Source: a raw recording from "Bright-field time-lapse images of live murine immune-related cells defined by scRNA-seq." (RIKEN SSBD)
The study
The depositors filmed single live mouse cells, then isolated each with an automated cell picker and profiled it by single-cell RNA sequencing, which gave the cell its type. One set covers three cell lines (T cell, leukemia, hematopoietic progenitor); the other covers primary blood CD4+ T, CD8+ T and B cells.

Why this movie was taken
It is one of many recordings pairing a cell's label-free appearance over time with its sequencing-defined type; it was not chosen for any event and may be uneventful. The cell was assigned to the leukemia line; the three lines were imaged as a mixture (inferred from the file name). Single greyscale panel, transmitted light, one focal plane, Nikon Ti2-E, 20x objective. Brightness is optical contrast and depends on focus; there is no reporter. 30 frames, 1 min apart, 0 to 29 min. The field is 32 x 32 µm, enlarged 4x from 100 x 100 px (0.08 µm per pixel as shown), with fixed contrast. The crop appears re-centred on the cell in each frame (inferred), so travel across the dish cannot be read. Any other cell in view is of unknown type. No treatment or stimulus is recorded; medium, temperature and substrate are unknown.

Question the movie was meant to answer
What do the outline, internal texture and surroundings of this cell look like over 29 min, and do they change?

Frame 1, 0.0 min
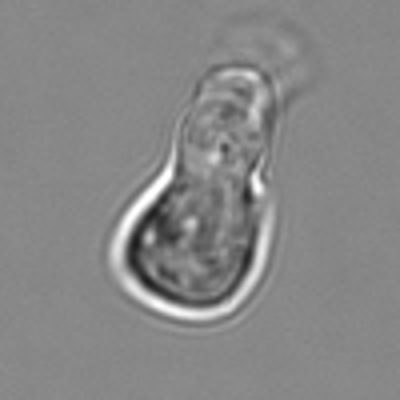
A single mouse leukemia-line cell, later typed by its own transcriptome, is being filmed without labels, so its contrast comes from thickness and refractive index. Blood-lineage cells like this are usually near-spherical in suspension, with a large nucleus in a thin shell of cytoplasm under a contractile actin-myosin cortex. In other leukocytes, local actin polymerisation pushes out a front while myosin contracts the rear, and pressure can also drive blebs where the cortex weakens. With no recorded stimulus, the movie asks how this cell's shape and interior behave when left alone.

The cell is already strongly polarised: it is about 20 µm long, with a bulky rounded body tapering through a neck into a narrower, blunt extension. The extension is probably a broad pseudopod. Its edge is much weaker than the body's refractive rim, which could mean that it is thinner or only that it lies nearer the focal plane, so whether it is spread on the substrate is open; leukocyte-like cells can also build free-standing sheets that touch no surface (PMC5614560). The body probably houses the nucleus, though no nuclear boundary is clear. Granules in both parts are probably vesicles, lipid droplets or mitochondria, and cytoplasm seems continuous through the neck. That favours one elongated cell over two touching cells, but a single frame cannot exclude a neighbour or late division. The faint veil beyond the tip could be thin, out-of-focus membrane or separate material. Direction of movement is not yet known.

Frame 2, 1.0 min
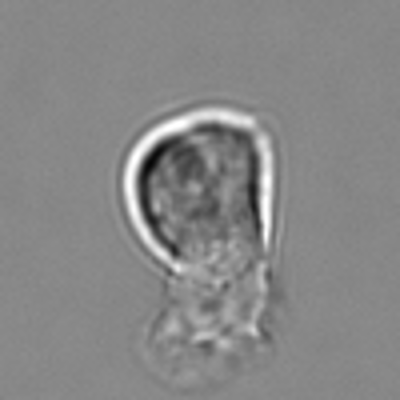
The cell has reorganised its long axis within one minute: its thick body now lies on the side where the extension was, and a broad protrusion spreads from the opposite side. The body is rounder, about 12 to 13 µm across, with a strong refractive rim that fades where it meets the sheet. Probably the old extension was withdrawn or filled by cytoplasm under myosin-driven contraction while actin polymerisation spread a new front, a polarity reversal. The whole cell pivoting about an attachment could look the same, and a one-minute gap with re-centring cannot separate these.

The sheet is roughly 10 µm long, with ridges across it that are probably membrane folds or ruffles, and a faint rounded margin beyond them. This margin makes it likelier that the earlier veil was also thin membrane. The sheet's faint, uneven margin and ridged surface suit a protrusion better than a rounded daughter cell, which weakens the late-division reading, although a weak edge can also mean that a part lies near the focal plane. Granules cluster at the sheet's base, probably organelles near the body boundary.

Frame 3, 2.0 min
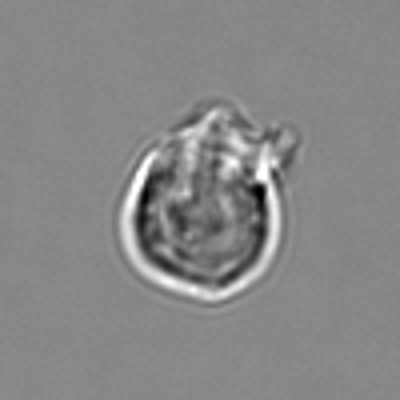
The cell has pulled into a more compact form, shortening from about 22 to 16 µm, and its thin, active side now faces the opposite way, back toward where the extension lay at the start. The broad sheet is gone, and a smooth, strongly refractive, slightly pointed margin has taken its place. Myosin contraction could retract a sheet this fast while actin pushes out membrane elsewhere. Two opposite switches in two minutes could come from whole-cell turning or rolling, but a weakly polarised cell opening unrelated fronts would look the same: in Dictyostelium, pseudopods made away from recent fronts point in nearly random directions (PMC2668753). With no internal landmark to follow and a re-centred crop, the two cannot be separated.

The new thin side is short and crumpled, with ridges running back over the body and a small knob at one shoulder. These are probably ruffles or folds of surplus membrane, and the knob may be a bleb or a curled lobe. Curved bands inside the thick body could trace the nuclear edge, though folded surface membrane could look the same.

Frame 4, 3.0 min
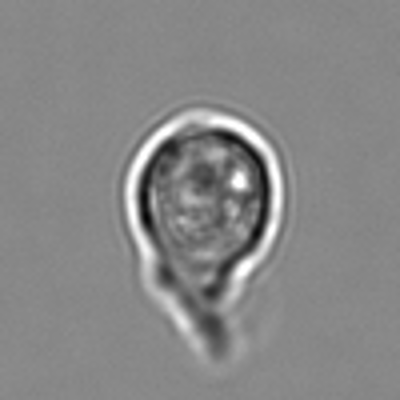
The cell has swapped its crumpled, compact form for a teardrop, with a smooth body about 12 µm across drawn out into a tapering tail about 8 µm long. The ruffled side is now enclosed by a strongly refractive rim, so its surplus membrane has been withdrawn, reabsorbed or turned out of view. The tail lies where the margin was pointed a minute ago, so that point may have been its start.

Cortical contraction could squeeze cytoplasm into such a process. In migrating leukocytes, a similar narrow tail forms as a myosin-rich uropod, but no spread front is visible opposite, so a narrow pseudopod or a tether to the substrate is equally possible. This third reversal of the thin side in three minutes still fits turning or rolling.

The granular interior narrows continuously into the neck, supporting a single cell. The tail's blurred tip is probably thin or out of the focal plane. A bright spot in the body may be a lipid droplet or vesicle.

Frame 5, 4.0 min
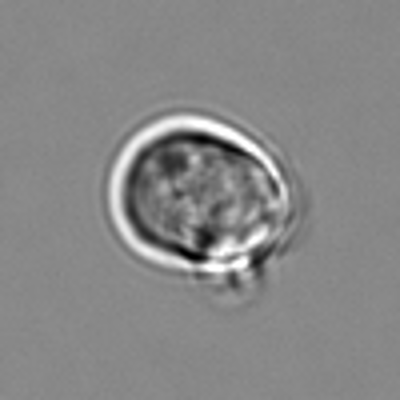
The cell has drawn in its tail and rounded up, shortening from about 20 µm to an egg-shaped body of roughly 14.5 by 12.5 µm. The body is now longer than before, as expected if the tail's cytoplasm flowed back into it, probably driven by cortical myosin contraction. Retracting about 8 µm within a minute is fast, and the tail could instead have tipped along the optical axis and be seen end-on.

Near the tail's former base, the cell carries a tight cluster of highly refractive ridges with a faint, rounded lobe beyond. These are probably folds of membrane left over as the tail shortened, or new ruffles and a small bleb. The strong rim also thins along the adjoining narrow end, where a new thin protrusion may be starting.

The active side has not flipped this time, so turning or rolling every minute is not required. The granules are rearranged and the earlier bright spot cannot be matched, so internal rotation cannot be traced.

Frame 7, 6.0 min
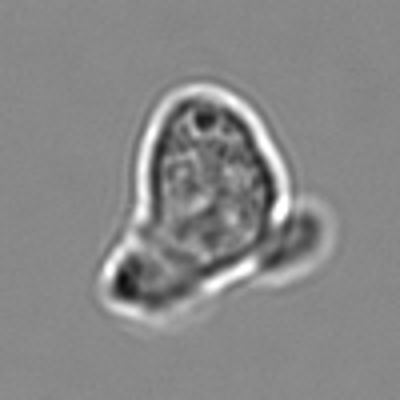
The cell has built a new protrusive end and then divided it into two lobes, while its opposite pole stayed smooth. Within the first minute the ruffled end opened into a thin, fan-like veil reaching about 4 to 5 µm beyond the body. By 6 min a thicker, strongly rimmed lobe and a thinner, rounded one, each about 5 to 6 µm across, diverge from the base. Actin polymerisation probably drove the veil, then persisted at two sites while the straight, refractive margin between them stalled or was held taut by contractile cortex. In Dictyostelium about a tenth of pseudopod splits make two equal arms like this, and one arm is later retracted (PMC2668753), but two blebs or sideways flow of cytoplasm could look similar.

The ridges at 4 min now look more like an emerging front than leftover tail membrane. Protrusion has kept to this end for three frames, so polarity can persist despite some turning of the body axis. A dark inclusion at the smooth pole, perhaps a vacuole, may match the earlier dark patch there, though focus limits that identification.

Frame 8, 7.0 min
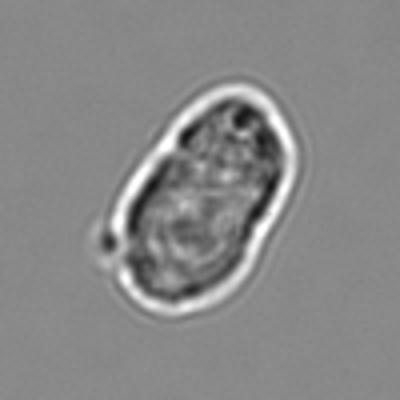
The cell has ended its split-front state within a minute: the thin lobe has been withdrawn, and the body now fills the region where the thicker lobe met the straight margin. It has become a smooth capsule about 19 by 11 µm with a strong refractive rim almost all round. Cortical myosin probably retracted the weaker lobe while cytoplasm flowed toward the other, so one front may have won, although both lobes could have collapsed together.

A knob about 2 µm across on the flank, near the former thick lobe, is probably leftover membrane or a small bleb. The dark inclusion remains at the smooth pole, strengthening its match with the one at 6 min and arguing against end-over-end rolling in this interval.

Curved bands in the formerly protrusive half may mark the nucleus moving in, but its edge is not certain. Shallow, offset indentations on the two flanks suggest uneven cortical tension; they are too slight and misaligned to indicate a division furrow.

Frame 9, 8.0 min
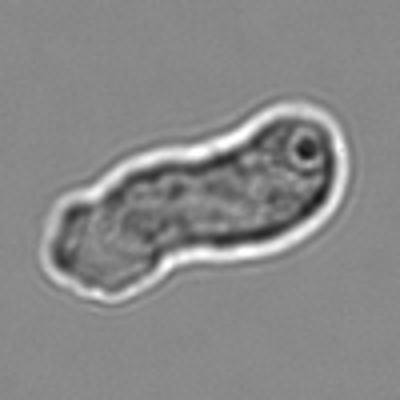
The cell has repolarised, stretching from a 19 µm capsule to about 25 µm while its trunk narrows from about 11 to 9 µm. Lengthening and narrowing together suggest that cortical contraction along the flanks is pushing cytoplasm forward while actin polymerisation expands the far end, though stretching between adhesions could contribute.

The new front is a broad lobe, set off by notches and nearly free of granules, as expected of an actin-rich pseudopod that excludes organelles. Its angular, scalloped margin fits actin-driven spreading better than a smooth pressure bleb. It opens toward the flank that carried the knob, now gone, so the knob may have been an early protrusion rather than leftover membrane.

The dark inclusion stays at the smooth pole, now round with a ring, probably a vacuole or lipid droplet in sharper focus. The rear has therefore kept its identity since 6 min, while the axis has turned by roughly 35°. The earlier curved bands are lost, so the nucleus cannot be followed.

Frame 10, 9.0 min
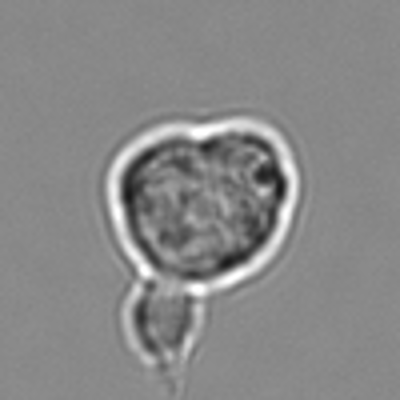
The cell has reversed its elongation within a minute, gathering most of its contents into a rounded body about 15 by 14 µm while a narrow process remains. Cortical myosin contraction probably drew the trunk's cytoplasm together. The process, about 6 µm long and joined by a neck roughly 4 µm wide, is nearly free of granules, like the broad front at 8 min. It may therefore be that front, narrowed as cytoplasm drained back, though a newly formed pseudopod is also possible. Its end tapers into thin strands reaching the crop edge, resembling the retraction fibres of other cells and hinting at a tether to the substrate; adhesion is not shown directly.

The dark inclusion still lies in the lobe away from the process, so the rear probably persists, now off-axis. Beside that lobe, a cleft probably deepens the flank concavity seen a minute ago, as the shortening cell buckled there. Being one-sided, it is a poor match for a division furrow.

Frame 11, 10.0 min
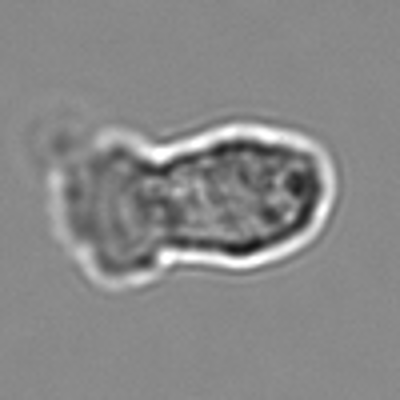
The cell has re-extended and rebuilt a broad front: the rounded body has become a trunk about 11 µm wide, and the whole cell is now about 23 µm long. The lobe is roughly 12 µm wide, broader than its 8 µm neck, and most granules stop at its base. Its weak edge and curved bands parallel to the margin suggest an actin-driven sheet with ruffles or folds, while contractile cortex probably narrows the trunk and pushes cytoplasm forward. Spreading between adhesions could look similar.

The dark inclusion has kept its place at the smooth pole, so the body did not turn appreciably. The front has instead shifted onto its axis, either by a new protrusion from the flank or by the old process swinging and widening. The lone cleft has relaxed or become one of the paired neck notches. The thin lobe again argues against division. A faint disc beyond its corner may be an out-of-focus bleb, lifted membrane or separate material.

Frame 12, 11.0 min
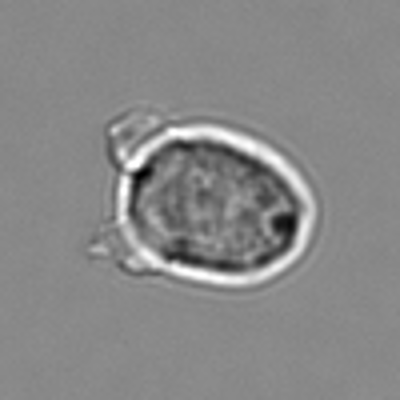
The cell has collapsed its broad front and rounded up again, shortening from about 23 µm to an egg-shaped body roughly 16 by 12.5 µm. The neck is gone and granular cytoplasm now reaches the blunt former front, so cortical myosin contraction probably pulled in the lobe as its contents drained back. A strong refractive rim closes this end, with thin, crumpled flaps at its two shoulders, the upper about 4 µm across and the lower drawn into a small point. They are probably remnants of the sheet's edges, left as its middle retracted faster, though new ruffles could look similar.

The cell has lengthened and shortened in alternate minutes since 8 min, suggesting repeated protrusion and contraction; faster cycles would be missed.

The smooth pole still holds a large dark inclusion and a smaller one, but their sideways order has reversed. The body may have rolled about its long axis, or the inclusions may have shifted or changed focus. The rear therefore probably persists, but one inclusion's identity is less secure than earlier notes implied.

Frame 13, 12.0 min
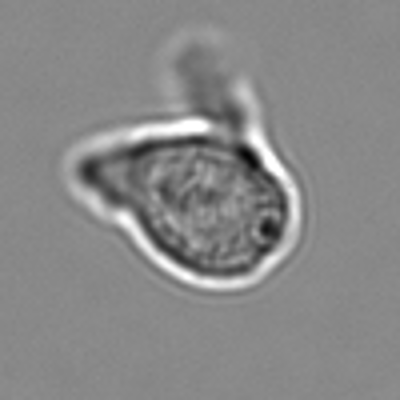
The cell has protruded again, continuing the alternation since 8 min, but its new growth is split between two sites. A tapered process extends about 5 µm at the former front, and a blunt one about 7 µm long and 4 to 5 µm wide rises from the flank. Actin polymerisation probably drives both, with cytoplasm pushed in by cortical contraction, though pressure-driven extension is possible.

The flank process is badly blurred while the body's granules are sharp, so it probably leaves the focal plane, reaching above or below the body. This weakens the idea that all the cell's protrusions spread flat on the substrate.

The processes may have grown from the two shoulder flaps. That would need a turn of roughly 45°, whereas the ringed inclusion at the smooth pole has moved only about 10°, so rigid rotation alone does not fit; either the fronts shifted along the cortex or they are new. Granules mostly stop at both bases, and the rear persists.

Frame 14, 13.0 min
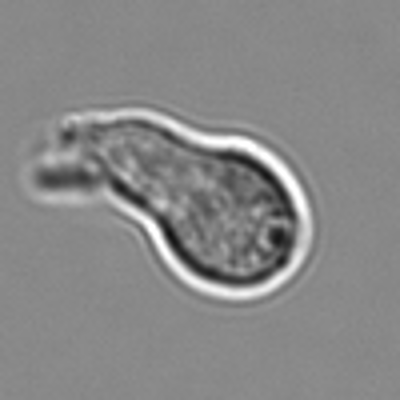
The cell has consolidated its two protrusions into one dominant front, withdrawing or absorbing the flank process while its rounded body elongates into a trunk about 20 µm long. Granules now fill most of the 6 to 7 µm-wide forward part, whereas earlier lobes were nearly free of them. Bulk cytoplasm has therefore moved in, probably driven by cortical contraction behind the broad constriction between rear and front.

The advancing end is ragged, with a small knob at one corner and a blurred, rod-like process about 4 to 5 µm long at the other. The rod could be the tapered process, now narrower and out of focus, or a new extension. The flank process sliding there seems less likely: it would have to travel roughly 10 µm, yet the ringed inclusion remains at the smooth pole, so the whole cell did not turn that far.

The rear thus still holds its identity, but a second consecutive minute of lengthening breaks the strict minute-by-minute alternation noted earlier.

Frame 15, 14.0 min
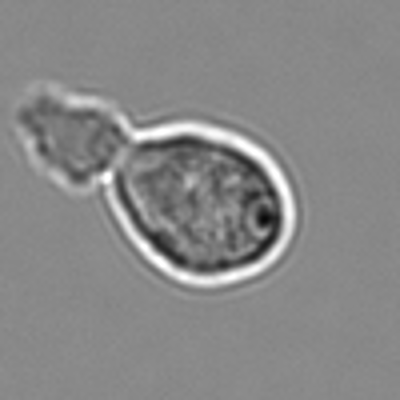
The cell has separated its contents again: the granule-filled trunk has flowed back into a rounded rear body about 15 by 12.5 µm, while a new thin lobe about 8 by 7 µm has opened ahead of it. Total length stays near 24 µm, so this is redistribution rather than simple retraction. Cortical myosin probably drew the trunk in and tightened the roughly 4 µm neck, where most granules now stop, while actin polymerisation spread the organelle-poor lobe.

The lobe's weak rim and ragged, scalloped margin resemble the fronts at 8 and 10 min, and fit a ruffling sheet better than a smooth bleb. The blurred rod is gone and may have been this sheet seen edge-on, although growth of a new sheet is equally possible. The thin lobe shows no sign of a nucleus, so the tight neck is not good evidence for division.

The ringed inclusion remains at the smooth pole, so rear identity persists. Bulk flow into the front at 13 min was therefore transient.

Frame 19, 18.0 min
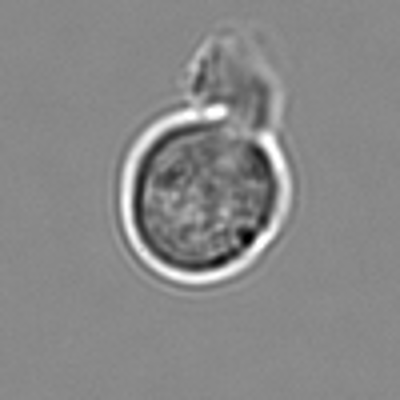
The cell has lost its long-held polarity and put out fronts at new sites in quick succession. The lobe present at 14 min gave way to a crumpled, organelle-poor flap by 15 min, and by 16 min the cell was an almost perfect sphere, about 14 µm across, with only a tiny knob left. Cortical myosin probably drew the thin membrane in. At 17 min a folded veil with a fine process stood beside the ringed inclusion; by 18 min it was gone there, and a ridged sheet 7 to 8 µm long had risen about 120° from the inclusion.

The inclusion kept nearly the same bearing from 16 to 18 min, so in-plane rotation of the body cannot explain these jumps. Actin assembly has probably shifted around the cortex, perhaps because rounding erased the front–rear bias, though out-of-plane turning or drift of the inclusion remains possible.

The inclusion therefore does not reliably mark the rear, contrary to earlier notes. The granular body stays round behind a narrow opening, so the new sheet has so far drawn in little cytoplasm.

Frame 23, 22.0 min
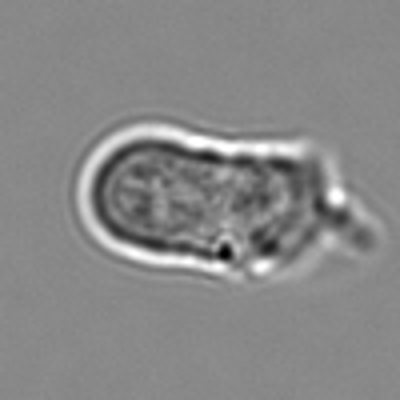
The cell has ended its rounded, front-hopping phase and polarised again, pouring granular cytoplasm into one dominant extension. The sheet from 18 min shrank to a ragged lobe by 19 min, while the body tapered toward it without filling it. By 20 min the body had rounded to about 14 µm, with a lobe at a new site closer to the inclusion. At 21 min a tiny spiky flap stood on the opposite side, but the rim remained thin near the inclusion.

The successful extension appears on that inclusion side at 22 min, so a weak cortical site there may have persisted. Within the last minute the cell stretched to about 24 µm, probably as cortical contraction drove cytoplasm forward; actin likely shaped the crumpled tip and its narrow process.

The inclusion held its bearing through 21 min, arguing against simple in-plane rotation, and now lies on the flank, near the base of the front. The far pole is smooth, so a different region of cortex now serves as the rear.

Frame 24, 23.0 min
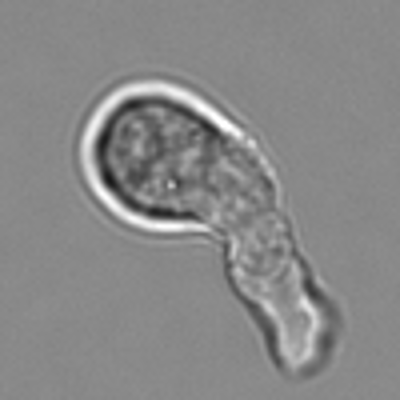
The cell has kept its new polarity and driven its front further, lengthening from about 24 to 27 µm. Granular cytoplasm now streams from the smooth rear, about 12 µm wide, through a bent trunk into an extension roughly 12 µm long and 6 µm wide. Granules pack its base but are sparse toward its tip, as expected if cortical contraction pushes contents into an actin-rich pseudopod. The extension follows the direction of the narrow process at 22 min, so that process may have widened into the front, although the whole cell could also have swung.

The extension's distal edge has contrast opposite to the rear's, while the junction looks sharply focused, so the cell probably slopes through the focal plane. A weak edge can therefore mean "in focus", making earlier claims of thin, flat lobes less secure.

The dark flank inclusion is no longer visible; the small bright spot inside the rear might be it at another focus, but cannot be matched.

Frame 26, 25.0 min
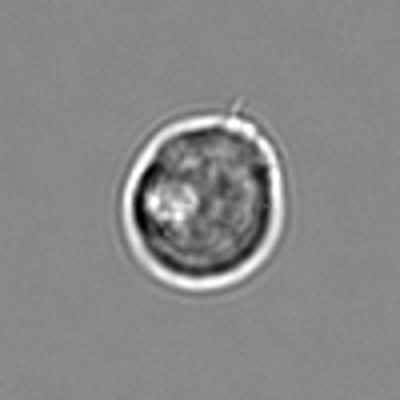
The cell has abandoned its longest extension and rounded up, falling from about 27 to 15.5 µm in the first minute, then to a near-sphere about 14 by 13 µm. Cortical myosin probably drew the front's cytoplasm back, with most of the shortening done by 24 min. Thin, crumpled membrane then still edged the former front side, with a flap about 3 µm across at one shoulder. By 25 min only bright beads and a hair-like spike remained, roughly 30° from the flap's bearing, probably its remnant or a retraction fibre.

This near-sphere resembles the one at 16 min, so full rounding recurs between polarised phases, and even a front filled with cytoplasm can collapse quickly. Its disc covers about 14% less area than at 16 min, so part of the cell may now extend along the optical axis, although a focus change could also shrink the outline.

A refractive cluster about 4 µm across has appeared in the body. It may be gathered vesicles or lipid droplets, or a folded protrusion seen end-on; it cannot be matched to the small dark inclusion near the smooth pole at 24 min. The rim's inner dark band stops abruptly on both sides of the spike-bearing cap, which may mark the cortex where a front could reopen.

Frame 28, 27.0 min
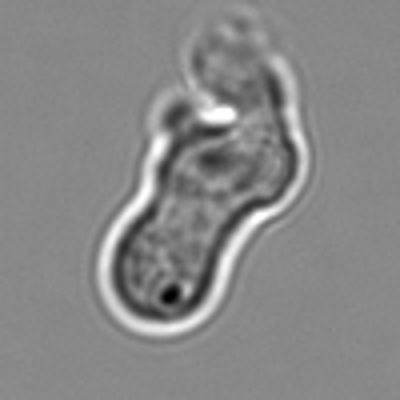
The cell has broken its rounded state and polarised again, reopening a front on the cap that carried the spike and beads at 25 min. This supports the idea that a weakened or actin-rich patch of cortex survived rounding. By 26 min a forked, blurred process about 6 µm long rose from this cap, while most cytoplasm stayed in a pear-shaped body. Over the next minute the cell stretched to about 27 µm, its rear narrowed from about 13.5 to 10 µm, and granular contents filled a swollen middle. Actin probably opened the front first, with cortical contraction then driving in cytoplasm.

The front now carries a blurred terminal lobe and a small shoulder lobe, separated by a highly refractive cleft, probably sharply folded membrane. Both lobes probably lie partly outside the focal plane. Curved bands in the middle might outline the nucleus moving forward, but folds could look similar.

The 25 min refractive cluster is gone, favouring a transient fold or focus effect. A dark inclusion again lies at the smooth rear, though its identity with earlier ones is unproven.

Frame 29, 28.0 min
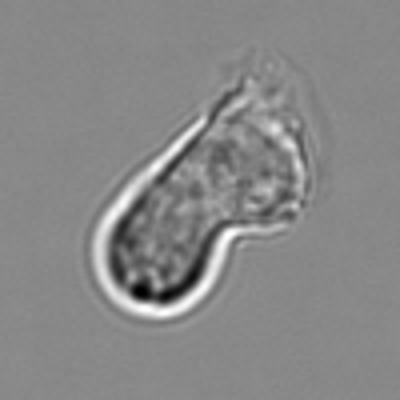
The cell has kept its rear and remodelled its front, replacing the folded, two-lobed end with one broad, fan-like front about 11 µm wide. The terminal and shoulder lobes and the cleft between them are gone, and the cell has shortened from about 27 to 20 µm, not counting thin membrane. The swollen middle has probably become this front as the lobes were drawn back or unfolded into it, with the concave flank sharpening into a near right-angled corner.

Granules now reach almost to the front's beaded margin, so cytoplasm has filled it. Beyond lies a faint veil 1 to 4 µm wide, probably an actin-rich sheet or ruffle, with a spike at one shoulder. Contrast reverses along this spike, so the front probably slopes through focus and its thinness is uncertain.

The dark inclusion stays at the smooth rear, shifted about 2 µm, which argues against another polarity reversal. The middle's curved bands have vanished, but this does not decide between folds that smoothed out and a nuclear edge that left focus.

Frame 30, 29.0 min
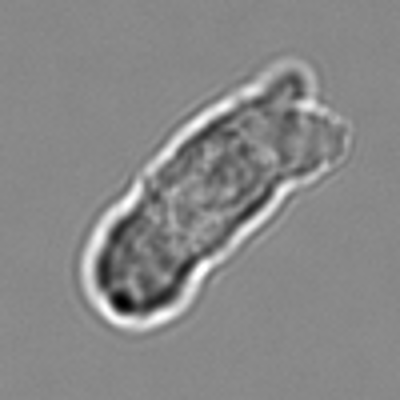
The cell has kept its polarity and lengthened again, from about 20 to 25 µm, as the fan-like front narrowed and the sharp bend in its flank straightened. Granular cytoplasm fills a trunk about 9 µm wide, probably squeezed forward by cortical contraction.

The veil and spike have given way to two fronts: a granule-poor lobe about 5 µm long with a thin, beaded margin, probably actin-rich, and a smooth, rounded shoulder lobe about 3 µm across. The shoulder lobe could be a pressure-driven bleb, though a folded part of the old sheet could look similar.

A shallow waist, with nearly opposite indentations, now lies about 9 µm from the rear. It probably reflects local cortical contraction or the edge of an internal mass; at about 8 µm wide it is not convincing evidence of division. Curved bands just ahead might outline the nucleus, but folds remain possible.

The dark inclusion still marks the smooth rear. Over 29 min, then, this cell repeatedly polarised, rounded and repolarised, with no recorded stimulus and no completed division seen.

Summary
A leukocyte changes shape by balancing actin-driven protrusion against cortical myosin contraction, with cytoplasm flowing between body and front. This is known from other cells; neither protein was imaged here. This leukemia-line cell was polarised at 0 min, with a thick body and a blunt extension. From 1 to 4 min its thin side changed direction repeatedly, by turning or by opening new fronts, and the cell became egg-shaped. From 6 to 14 min protrusions came and went, mostly away from a smooth pole holding a dark inclusion: a split front at 6 min, broad organelle-poor lobes at 8, 10 and 14 min, and near-complete retraction at 11 min. The cell was almost spherical at 16 min, then put out brief fronts at separate sites. It polarised again at 22 min, reached about 27 µm at 23 min, shortened to 15.5 µm at 24 min and was nearly round at 25 min. A new front opened by 26 min, and the cell ended elongated, about 25 µm long.

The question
The movie answers clearly that the outline changes: compare the two-lobed front at 6 min, the egg shape at 11 min and the long forms at 22 and 29 min, with the near-spheres at 16 and 25 min; length-to-width ratio ranged from about 1.1 to 2.5. The interior is answered partly. Granules fill some extensions (13, 28 and 29 min, and the base of the one at 23 min) and are sparse in others (8, 10 and 14 min), but a single focal plane leaves the nucleus unidentified and the inclusions uncertain. It also cannot tell a thin lobe from one that merely lies in focus. The surroundings are mostly empty, apart from faint veils (0 and 10 min) that may be the cell's own membrane; no neighbour is clearly seen. Re-centring hides migration. Of three other recordings of this line, two cells also kept remaking their protrusions and one stayed round throughout (ratio 1.05 to 1.15), and a hematopoietic progenitor cell protruded too. The behaviour is therefore shared, but neither universal in the line nor specific to it.

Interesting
1. The cell polarises and rounds repeatedly without a recorded stimulus, which could reflect self-generated polarity or weak adhesion. Dictyostelium also extends ordered pseudopods without external cues (PMC2668753). The shape cycle is certain, its cause is not. Uncropped imaging every few seconds, on adhesive and non-adhesive surfaces and with Arp2/3 or myosin II inhibitors, would separate these.

2. The cortex may sometimes remember a front: the 26 min process rose from the cap that bore beads and a spike at 25 min. Yet from 17 to 21 min fronts opened at several widely separated sites while the dark inclusion kept its bearing within about 12°, so in-plane spinning of the body does not explain those jumps. Dictyostelium keeps a memory of recent pseudopod positions (PMC7465517). Confidence in memory here is low to moderate, because the cell may have turned out of plane. Volumetric imaging of F-actin and myosin, with a surface landmark, would test it.

3. A dark inclusion often lies at the smooth pole (6, 11 and 29 min) but was on the flank, near the front's base, at 22 min. It could be a vacuole or lipid droplet carried by cytoplasmic flow, or several bodies at different focus. Its recurrence is fairly secure, its identity is not. Lipid and lysosome dyes with z-stacks would decide.

